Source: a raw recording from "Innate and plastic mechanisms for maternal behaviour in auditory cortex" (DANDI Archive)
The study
Mouse pups away from the nest emit ultrasonic distress calls, and virgin females can learn to retrieve them while co-housed with a mother and litter. The authors image calcium in excitatory or inhibitory neurons of the auditory cortex of female mice during pure tones, pup calls and altered calls, asking how much sensitivity to calls is innate and how experience and oxytocin shape it.

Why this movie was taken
It is one of many recordings made at stages of co-housing, to compare responses across sounds and experience. Mouse NV43 (C57BL/6), a co-housed virgin female, had just begun to retrieve pups. Pitch-shifted versions of one pup call were played; the session name suggests call 'j3a' shifted by 3, 6 and 9 semitones (our reading). Sound times are not stored. In vivo two-photon imaging of excitatory neurons; the calcium indicator is not named, and a cell brightens as calcium rises with firing. One grey panel, raw frames 461-694 of 980, about 3.9 frames per second, 59.14 s. Running mean of 3 frames (0.8 s), light smoothing, fixed contrast; no correction of motion or bleaching. Scale not recorded; the picture may be rotated or mirrored. The excerpt was not chosen for its content and may be uneventful.

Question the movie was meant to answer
Do excitatory neurons change in brightness while pitch-shifted calls are played, and if so which cells and when?

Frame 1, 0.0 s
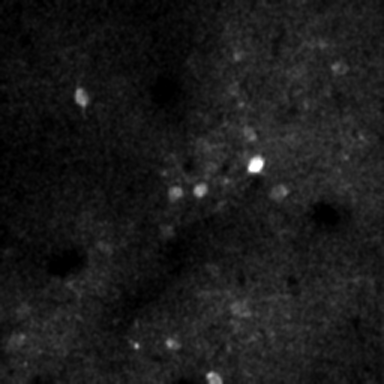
The excitatory neurons here belong to the auditory cortex of a virgin female who has just begun retrieving pups. In such cortex, thalamic and local inputs drive pyramidal cells to spike, calcium enters through voltage-gated channels, and the indicator brightens, then fades over one to a few seconds as pumps clear the ion. Responses are typically sparse (PMC2214813), with local inhibition helping to set which sounds recruit a cell. By shifting one pup call in pitch, the experiment asks how far from the original a call can move and still drive these neurons, a measure of how broadly the newly relevant sound is represented.

At this moment few cells stand out. One soma right of centre is bright enough to saturate the display, two adjacent central somata and a cell at the far side are moderate, and several others barely rise above the faint neuropil of dendrites and axons. Dark rounded gaps and an oblique dark band are probably blood vessels, whose plasma and blood cells lack indicator and which can shade tissue below. A single frame cannot separate firing from strong indicator expression or chronically high calcium in an unhealthy cell, so the bright soma may not be active. Each cell's present level is the baseline against which transients must be judged.

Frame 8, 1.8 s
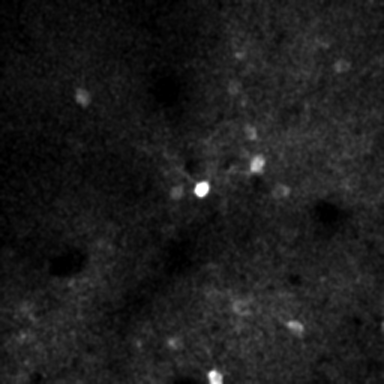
The active set of excitatory neurons is changing cell by cell. The soma that saturated the display decays steadily to a moderate level, which suggests that it was clearing calcium after an earlier burst; this weakens my earlier idea that its brightness was only strong expression or poor health. By about 1.0 s a previously undetectable neuron in the lower part of the field and the cell at the lower edge have brightened. The inner of the two central neighbours then climbs to saturation between 1.0 and 1.5 s, with a thin process, probably a dendrite, now visible leaving it. Its partner dims meanwhile, as does the isolated far cell.

The fast rise and slower falls fit spike-driven calcium entry followed by pumping and buffering. Opposite changes in adjacent cells argue against focus drift alone, although slight tissue movement could contribute to the lower cell's appearance. Frame averaging blurs exact onsets, and without sound times these may be call responses or spontaneous firing.

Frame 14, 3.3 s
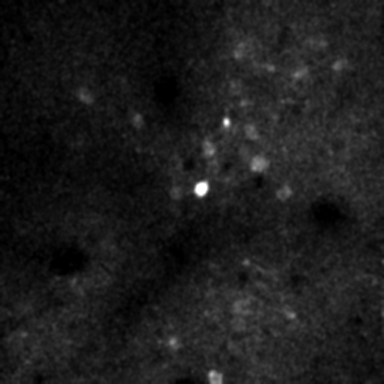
The earlier transients are winding down before a second set of structures appears. The soma that began the excerpt saturated keeps dimming, as does the cell at the lower edge, and the lower-field neuron has nearly gone by 2.6 s, consistent with calcium clearance. The inner central neuron stays saturated, so it may still be firing, or its decay may be hidden above the display ceiling.

Between 2.8 and 3.3 s several somata emerge together above and beside the central group, along with a very bright spot too small for a typical soma, probably a dendrite or the edge of a cell. The neuropil around them brightens by about 15% at the same moment, while the ring-like soma to the right and other weakly glowing cells hold their level and the tissue hardly moves sideways. A brief shared excitation of this part of the network therefore explains the group better than a change of focus. A slight depth shift remains possible, because a dark gap deepens and a ring-like soma loses definition in the lower field. Whether the shared input was a call cannot be told without sound times.

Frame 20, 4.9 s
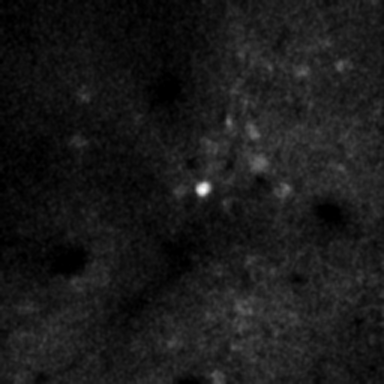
The excitatory population is quieting, with no new strong transient. The group that emerged by 3.3 s fades over about a second and the neuropil around it falls back too, as calcium clearance after a brief shared burst would predict. The inner central neuron outlasts it, dropping just below saturation at its rim by 4.9 s, so its calcium is probably falling at last, although the display ceiling hid when that began.

The small spot loses half its brightness within about a second of its peak, faster than most somata here clear, which suits a thin dendrite. A dim rounded soma shows beside it at 3.6–4.1 s and then fades, so the spot could be that cell's edge or a separate structure touching it. Two somata right of centre barely change, so the fading is not a general loss of focus. The tissue jitters sideways slightly and some thin lower-field processes vanish by about 4.4 s, so movement may contribute there. A shared call response remains unproven.

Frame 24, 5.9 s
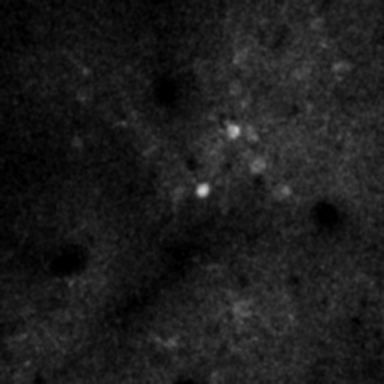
A neuron above the central group, the left member of an adjacent pair, probably fires a burst as part of a wider population event. Its soma is barely visible at 4.9 s, rises from about 5.1 s and is the second-brightest cell by 5.9 s, while the soma touching it hardly changes. The neuropil across the upper half of the field brightens by about a quarter over the same second, and the lower half much less. Neuropil pools calcium from many dendrites and axons, so a large set of inputs or local fibres has probably become active together, with this cell among the few somata driven strongly. Such a brief, regionally confined rise is what a sound-evoked volley could produce, although a spontaneous network event would look alike.

The small bright tip beside this soma keeps fading while the soma brightens, which suggests that the tip belongs to another structure. The inner central neuron stays in place and declines gradually, most clearly after 5.4 s, consistent with calcium clearance outpacing entry. Without sound times no call can be assigned.

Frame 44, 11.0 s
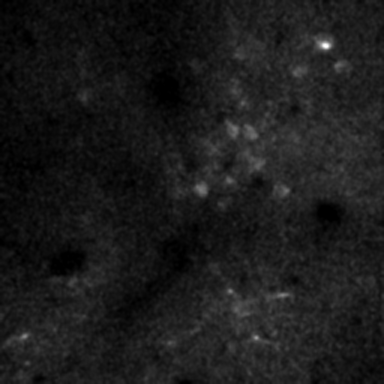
Activity passes from the earlier somata to small structures, probably dendrites, and then to a new neuron. The inner central neuron and the one above the group fall to modest levels by about 8 s, as expected when calcium clearance outpaces entry, while the tissue jolts sideways and back between about 6 and 7.5 s, which softens detail briefly.

A second brief group event begins at 8.4 s. A spot too small for a soma, beside the inner neuron, saturates at 9.2 s and is faint by 11.0 s; the neuron above the group, its bright tip, a cell at the far left and a lower-left process with a thin extension all rise with it, and the upper neuropil brightens slightly. Nearby somata change much less, favouring real calcium entry, probably in dendrites cut crosswise, through some shared input.

Between 10.2 and 11.0 s a neuron at the upper right brightens to saturation, while its two neighbours stay steady, making this a stronger candidate for firing. Thin lower-field processes and a small spot rise simultaneously, so these dendrites and the neuron may share input. Without sound times, none can be assigned to a call.

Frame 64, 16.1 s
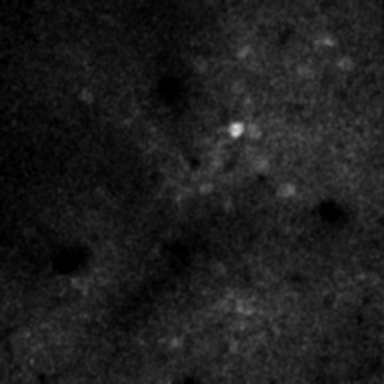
After several quiet seconds, the left member of the pair above the central group fires again, probably in a burst, and the neuropil rises with it. Until 15.4 s both members are dim. By 16.1 s the left one has a rounded soma near saturation, while the partner touching it stays dim. Its small neighbouring tip does not light up, so that tip probably belongs to another cell or dendrite. Across the upper field the neuropil brightens by about a quarter, as it did near 6 s when this same neuron fired. The two events are about 10.3 s apart. Recurrence of one cell together with a regional volley is what a repeated sound could produce, though two events cannot prove it.

The tissue shifts sideways about a second earlier, around 14.3–15.1 s, and then holds still, so movement hardly explains the burst. The upper-right neuron holds saturation to 11.8 s, then dims over about 4 s, a fast fall followed by a slow tail, so it may have kept firing weakly. The thin lower-field processes largely vanish by 11.8–12.8 s while this soma is still bright, which weakens the idea of a shared, equally lasting activation.

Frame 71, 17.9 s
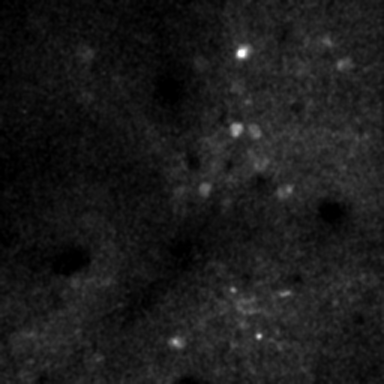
Firing passes to widely separated excitatory neurons just after the population event, while the left member of the pair clears its calcium. That cell dims steadily to a moderate level by 17.9 s, which fits pumping after a burst, and its touching partner hardly changes. A compact structure in the lower field, probably a soma or part of one, rises by 16.4 s, peaks near 16.9 s and is already fading by 17.4 s. A neuron near the top of the field starts rising at about 16.6 s and saturates by 16.9–17.4 s, then stays there, probably from continued calcium entry or a decay hidden above the display ceiling. Its brightest part is smaller than the soma, so an overlying dendrite may contribute. The inner central neuron makes a small step up at the same time, from dim to modest.

Three cells rising within about half a second of one another, as the neuropil event peaks, could share its input, but frame averaging blurs onset order, and chance coincidence is possible. Small lower-field spots and a short process, probably dendrites, emerge only from 17.4 s, so they follow a separate drive. The tissue stays almost still meanwhile, so focus explains little of this.

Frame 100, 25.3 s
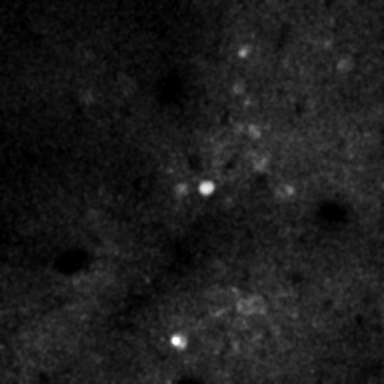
Two separated excitatory neurons probably fire in bursts twice in this interval, roughly together each time. The inner central neuron and the lower-field soma, probably the compact structure that peaked near 16.9 s, are both bright to saturation by 19.2 s, fade, and brighten again at 25.3 s. The lower cell falls nearly to its surroundings by 24.1–24.6 s, while the central one levels off at a moderate glow, so it may clear calcium more slowly or keep firing. The ring-like cell to the right looks much the same at 17.9 and 25.3 s, yet both active somata are far brighter at 25.3 s, so depth alone is a poor explanation. The central cell's outer neighbour joins with a small transient near 24.8 s.

The top neuron follows another course, dimming by 19.2 s, recovering near 21.5 s and fading again. A thin process beside the lower soma shows at both its peaks, perhaps its dendrite. Other lower-field processes and spots, at the sites active near 11 s, peak at about 18.4 and 19.7 s and fade by 21 s, so the same dendrites have probably been driven again. Neither pair of bursts comes with a neuropil-wide rise like those near 6 and 16 s. Recurrence six seconds apart could still reflect repeated sounds, but two coincidences cannot exclude spontaneous firing.

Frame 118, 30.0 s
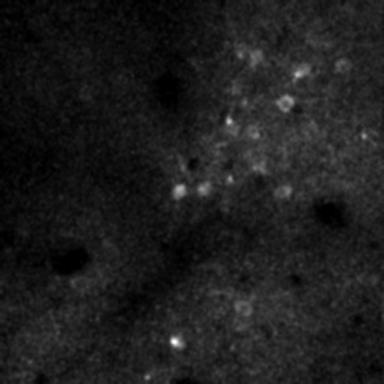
The left member of the pair fires a third time as the central and lower-field neurons part company. It brightens at 26.1 s beside a steady partner and fades over about 3 s. The upper neuropil rises slightly with it, so cell and neuropil have now risen together three times, at intervals close to 10.2 s. That regularity favours a timed stimulus over chance, though sound times are lacking. The central soma fades to a modest level by about 28.4 s, as expected when calcium clearance outpaces entry. The lower soma stays saturated through 28.4 s and only then dims, so it probably kept firing. The central neuron's outer neighbour rises abruptly by 29.2 s while the cells around it barely change, a good candidate for firing on its own.

By 30.0 s a different, local group lights up. A ring-like soma, whose dark centre is probably an indicator-poor nucleus, appears with another soma at the upper right, the bright tip above the pair and scattered small spots, while the neuropil around them brightens by about a third. Cells slide sideways slightly as this starts, but weakly glowing somata nearby keep their level, so a synchronous burst in this patch of network is likelier than a depth shift. It falls outside the 10 s rhythm, so it is probably spontaneous or movement-related.

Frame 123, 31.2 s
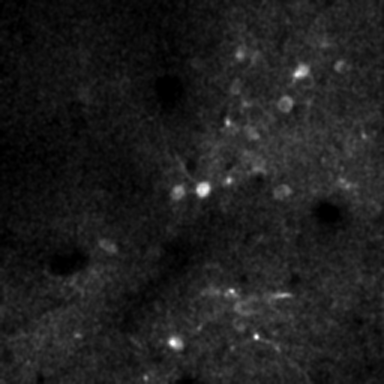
The inner central neuron probably fires another burst. It stays modest until 30.7 s, climbs by 31.0 s and is near saturation by 31.2 s, while its outer neighbour, which rose earlier, fades. Such opposite changes side by side fit fresh calcium entry in one cell and clearance in the other better than defocus. The thin process beside it sharpens as the soma peaks, as at 1.5 s, which supports its being this cell's dendrite. The lower-field soma remains bright, and this time the two rises do not coincide, weakening the case for a common drive.

The group event at the upper right peaks and starts to clear. The process-bearing soma there, a different neuron from the one that fired at 11 s, saturates at the process end by about 30.5–30.7 s. The ring-like soma below it peaks at 30.2–30.5 s, then dims over about a second, and the tip and spots follow the same course. Rapid rise and smooth decay, without the tissue sliding back, suit a brief shared burst. Thin lower-field processes brighten together from about 30.7 s, as at 11 and 18 s, so the same dendrites are probably driven again, and an elongated soma beside the left vessel begins to rise.

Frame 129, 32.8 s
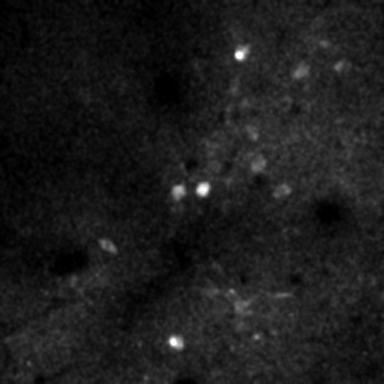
The neuron near the top of the field probably fires a fresh burst. Its level is low until 32.0 s, then climbs to saturation within about 0.8 s while most surrounding structures hold steady or fade, so movement is a poor explanation. As at 17 s, the brightest part is a compact spot against a dimmer soma, perhaps a dendrite base or the best-focused edge.

The group that fired near 30 s is clearing its calcium. The ring-like soma fades gradually until almost lost, along with the bright tip above the pair and the lower-field processes, and the process-bearing upper-right neuron dims too, while the tissue stays still. The elongated soma beside the left vessel instead climbs to a moderate level and holds it, so it is probably firing at a low rate.

The inner central soma stays saturated until about 32.5 s and then eases slightly, although its thin process fades earlier, as thin processes with a large surface for their volume would if they clear calcium faster. The lower-field soma remains bright, consistent with continued firing. No call can be assigned.

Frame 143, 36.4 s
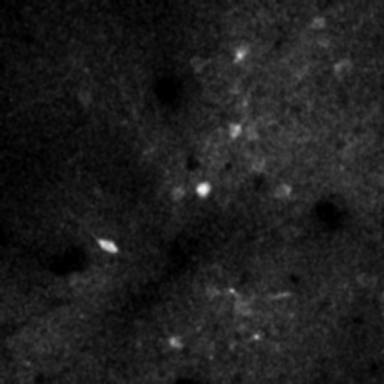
Two separated excitatory neurons probably fire new bursts together, and then the left member of the pair answers for a fourth time. The elongated cell beside the left vessel stays moderate until 34.1 s, then saturates by 34.6–35.1 s, and thin processes extend from its tips, as expected if calcium also rises in its dendrites. The inner central neuron eases until 34.1 s, re-brightens over the same second, and dims slightly by 36.4 s. Its outer neighbour fades throughout, so defocus is a poor explanation for either rise, although the tissue slips sideways briefly near 33.5–34 s. The lower-field and top neurons lose brightness gradually, consistent with clearance after firing.

From about 35.8 s the left member of the pair brightens beside a dim partner, and the upper neuropil rises strongly with it. Earlier joint rises began near 5, 15.6 and 26 s, so four have now followed one another at about 10.2 s, which is hard to attribute to chance. A trial schedule that plays one sound every ten seconds would explain it, and would make this cell the best candidate for a call response. The bursts at 34 s fall outside that rhythm. Lower-field processes re-brighten from 35.6 s, probably as another dendritic event.

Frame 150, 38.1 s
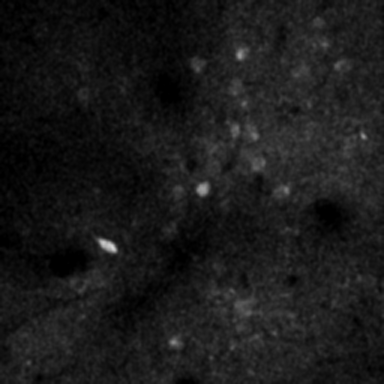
The population event crests and the active excitatory neurons then mostly clear calcium, with no soma showing a convincing new burst. The upper neuropil peaks near 36.6 s, about a third above its resting level, and subsides within about 1.5 s. The left member of the pair peaks with it and declines more slowly, to about half by 38.1 s, the same rate as after its earlier bursts, so clearance alone explains the fall. Its partner stays level. The inner central neuron dims steadily from saturation to a moderate level. The elongated cell beside the left vessel stays close to saturation, so it may still be firing, or the display ceiling may hide its decay.

The sharp lower-field process and its bright spots, which rose just before, fade between about 36.9 and 37.9 s as dendrites clearing calcium would. A spot too small for a soma appears near the far side at 37.1–37.6 s and weakens by 38.1 s. The same place flashed near 6.7 and 30.4 s, so it is probably a dendrite with its own repeated transients rather than a structure drifting into focus.

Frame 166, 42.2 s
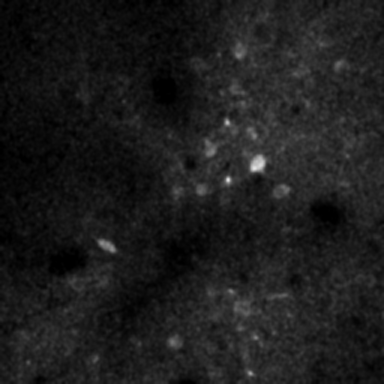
A single excitatory neuron right of centre fires the clearest burst so far, filling both its soma and dendrites with calcium. Faint at 38.1 s, it becomes a bright ring around a dark, probably indicator-poor nucleus by 38.9 s, then saturates by 39.4 s with several fine dendrites radiating from it. Spikes propagating back into dendrites could produce this pattern. The adjacent ring-like soma barely changes, so movement alone is a poor explanation. The dendrites largely fade by 40.2 s while the soma stays saturated until about 41.0 s, then declines. Thin processes often clear calcium faster because of their high surface-to-volume ratio, although the display ceiling may exaggerate the difference. The burst falls between the ten-second population events, so nothing ties it to them.

The elongated cell keeps its fine processes through 39.4 s, then drops to moderate by 40.2 s; the inner central neuron continues fading. A soma above the central group brightens near 40.5 s, and by 42.2 s it brightens again with two small spots, one the tip above the pair, and a lower-field process. Most of these structures flashed near 3, 9 or 30 s, the upper neuropil rises with them, and the tissue holds still, so this is probably another brief network event rather than a depth shift. A call response remains unproven.

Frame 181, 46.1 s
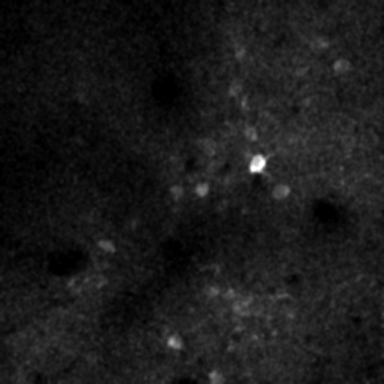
The neuron right of centre probably fires a second strong burst. After a smaller re-brightening at 43.0 s, it declines to a moderate ring by 45.6 s, then saturates at 46.1 s with short dendrites again visible. The ring-like soma beside it barely changes, favouring calcium entry over defocus. Its brightenings near 39, 43 and 46 s are roughly evenly spaced, but they do not keep time with the ten-second population events, so intrinsic bursting or spontaneous input is the simpler reading.

Two other neurons also produce transients. The lower-field soma jumps from dim to saturated by 43.0 s and fades from about 44.0 s; the inner central neuron starts later, peaks at 44.0 s and then clears. This stagger argues against a single movement artefact, and the tissue is almost motionless, but shared input with different delays remains possible. The elongated cell keeps dimming, consistent with clearance.

The small bright spots near the central group fade by about 44 s, the fast decay expected of dendrites clearing calcium. A soma at the lower edge rises from about 42.5 s, when the lower-field soma does, and stays faintly bright, so it may have joined the same event.

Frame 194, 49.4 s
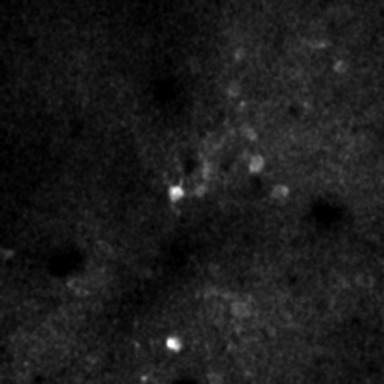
The population event returns weakly, and firing then passes from the neuron right of centre to two others, one after the other. From about 46.3 s the upper neuropil brightens, peaking near 47.1 s about 10.4 s after its last crest, but this time the left member of the pair barely lifts. The event therefore keeps its timing while its hold on that cell weakens, as a less preferred call version, adaptation or a change of state could cause.

The right-of-centre neuron's short dendrites are lost by about 47.1 s and its soma falls from saturation to a moderate ring by 49.4 s, consistent with calcium clearance. The lower-field soma climbs between 46.6 and 47.6 s, just as the neuropil crests, stays saturated to 48.9 s, then eases slightly. The inner central neuron keeps dimming, while its outer neighbour, barely visible at 48.4 s, becomes moderate by 48.9 s and saturates by 49.4 s with a thin process, probably a dendrite. Opposite changes in these neighbours favour a burst over defocus, and the staggered onsets argue against one simultaneous drive.

The elongated cell fades into the neuropil while a process appears at the far-left edge and a diffuse strip above the inner neuron; the tissue slips sideways a little near 48 s, so movement may contribute to these.

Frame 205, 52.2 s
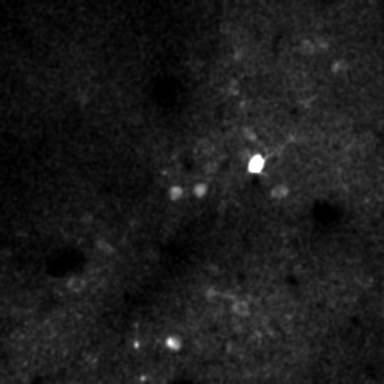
Excitatory neurons take turns again, ending with a very strong burst in the cell right of centre. The outer central neighbour holds saturation to 49.9 s, then clears calcium to a moderate level, while the inner central neuron jumps by 50.4 s and fades after 50.7 s. A ring-like soma at the upper right brightens with it and dims sooner, while other faint somata nearby hold steady, so the two cells may have shared input.

The neuron right of centre edges up at 51.2 s, becomes a bright ring around its probably indicator-poor nucleus at 51.7 s, and by 52.2 s saturates throughout with a long dendrite visible. Its ring-like neighbour barely changes, so calcium entry, with spikes probably invading the dendrite, is far likelier than defocus. The neuropil shows no matching regional rise, and the burst falls about midway between the ten-second population events, so this cell is probably driven by something other than them.

The lower-field soma eases slowly, while small spots beside it brighten, probably dendrites active on their own course.

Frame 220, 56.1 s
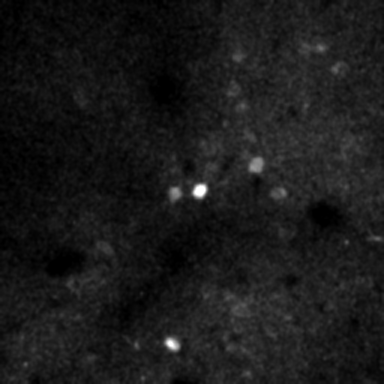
The excitatory neuron right of centre clears calcium from its strong burst while the inner central neuron fires a new one. The first cell stays saturated to 52.7 s, then dims over about 3 s to a moderate level. Its dendrite is nearly gone by 53.0 s, ahead of the soma, as after its 39 s burst, which fits faster clearance from thin processes. A darker centre returns at 54.3–55.3 s, so saturation had probably hidden the indicator-poor nucleus.

The inner central neuron is dim at 54.3 s, bright by 54.8 s and saturated by 55.3 s. Its outer neighbour starts at the same time but rises much less, peaking near 55.6–55.8 s, while the ring-like soma hardly changes. Shared input could drive both neighbours to different degrees, and the steady soma argues against depth movement. The lower-field soma climbs earlier and in two steps, from about 52.4 and 53.5 s, to a peak near 54.0 s and then eases, so it has probably fired again; small spots beside it, probably its dendrites, rise and fall in the same interval.

The right-of-centre neuron stays out of this sequence, and no call can be assigned.

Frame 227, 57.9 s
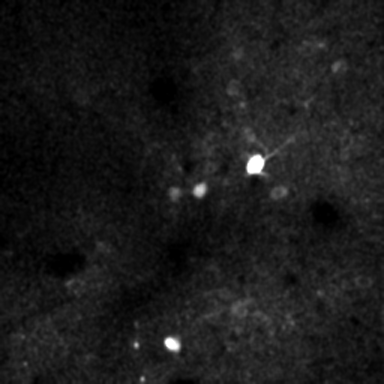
The neuron right of centre probably fires another strong burst while the inner central neuron clears calcium from its last one. The first cell is still dimming at 56.8 s, shows a bright ring around its probably indicator-poor nucleus by 57.3 s and saturates throughout by 57.6 s. A long dendrite and fainter branches become visible with the soma, consistent with spikes invading them. The adjacent ring-like soma keeps its brightness, leaving calcium entry the better explanation.

Just before, from about 56.6 s, the upper neuropil brightens slightly and peaks near 57.1 s, ten seconds after its last crest. The left member of the pair, once strongly driven at these moments, now barely stirs. The population event thus recurs on time but weakly. The right-of-centre burst follows its start by about half a second, yet this cell's earlier bursts did not keep that rhythm, so the coincidence may be chance.

The lower-field soma eases until about 56.8 s and re-brightens by 57.6–57.9 s. A small spot and thin processes beside it rise in step, as they did near 54 s, so they are probably its own dendrites or fibres sharing its input.

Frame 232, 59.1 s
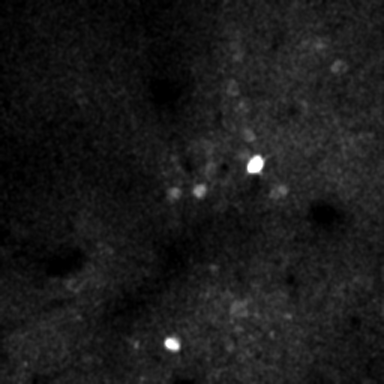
The neuron right of centre is probably past the peak of its burst, and no other cell starts a convincing new one. Its long dendrite fades from 58.1 s and is only a stub by 58.6–58.9 s, while the soma stays saturated. The dendrite dimmed before the soma after its earlier bursts too, in keeping with faster clearance from thin processes, although the display ceiling hides any decay in the soma. The ring-like neighbour keeps its overall brightness, so defocus adds little.

The inner central neuron slowly clears calcium, and the lower-field soma stays near saturation, so it may still be firing, while the spots beside it fade.

Over the excerpt, two kinds of activity stand out. The upper neuropil, and with it the left member of the pair, brightened about every 10.2 s, six times for the neuropil, although the cell all but dropped out in the last two rounds. That regularity points to a timed stimulus. The most conspicuous neurons, including the one now saturated, burst strongly and repeatedly at other, staggered times while their neighbours changed little. That supports sparse, cell-specific firing not obviously tied to the schedule. Without sound times it still cannot be shown which pitch shift, if any, each event answered.

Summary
In auditory cortex, excitatory neurons integrate thalamic and local input. When they spike, calcium enters and the indicator brightens, then fades as pumps clear it. Two kinds of activity appear. First, the neuropil of the upper field brightened briefly about every 10.2 s, cresting near 6.1, 16.4, 26.4, 36.6, 47.1 and 57.1 s. The left member of the pair above the central group fired with it near 5.9, 16.4, 26.4 and 36.6 s and barely lifted at the last two. Second, other neurons burst at staggered times. The neuron right of centre began saturated, stayed low for over 30 s, then burst near 39, 46, 52 and 57 s, with a smaller event at 43 s. The inner central neuron peaked near 1.5, 19, 25, 31, 35, 44, 50 and 55 s, and the lower-field neuron was active near 17, 19, 25–34, 43, 48 and 53–59 s. An upper-right cell (11 s), a top cell (17, 21 and 33 s) and an elongated cell beside the left vessel (35 s) joined briefly. Small groups of somata and spots flashed together, with some neuropil, near 3, 9, 30 and 42 s. Weakly glowing somata stayed steady throughout and the tissue slid sideways by no more than about half a soma, so depth movement probably explains little of this.

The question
The movie answers this partly. Excitatory neurons do change brightness while calls are played. The best candidate for a sound response is the left member of the pair, with the neuropil around it, because it recurs on a fixed cycle while the partner touching it stays level. In a second pitch-shift recording of this mouse the same cell fires in all six cycles at the same point of a 40-frame cycle, and the neuropil follows that cycle there, in a tempo-morph recording of this mouse and in another mouse, so 40 frames is probably the trial length. The brightest neurons (right of centre, inner central, lower-field) rise and fall selectively but do not consistently follow it, so their bursts are probably spontaneous or state-driven. Which event answered the 3-, 6- or 9-semitone shift is not answered: sound times are missing, and a sound-triggered movement or change of arousal could also be time-locked (in mouse visual cortex, small sound-evoked body movements predict much of the activity evoked by sounds, PMC9905016). Saturation and averaging further limit onset timing and response size.

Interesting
1. One neuron and a broad patch of neuropil share a ten-second rhythm, yet few other somata join. Many inputs may arrive while inhibition lets few cells spike. The rhythm is firm; the link to calls is probable. The cell weakened in the last two rounds while the neuropil persisted, which could reflect pitch preference, adaptation or state. Aligning many trials to the sound log, by pitch shift and with silent trials and face video, would test this.

2. The neuron right of centre switched from long quiet to repeated bursts about 3–6 s apart, off the ten-second cycle. Its dendrites dimmed before its soma each time (near 40, 47, 53 and 58 s), as thin processes may clear calcium faster after back-propagating spikes. Confidence in the bursts is high, in the mechanism moderate, because saturation hides somatic decay. Fast unsaturated volumetric imaging of soma and dendrite would separate these.

3. The small group events near 3, 9, 30 and 42 s reused some of the same structures, notably the tip above the pair and a spot beside the inner neuron, outside the cycle. They may be spontaneous network events through shared input. Confidence is moderate. Recordings without sound, with movement and pupil size monitored, would show whether they depend on state.

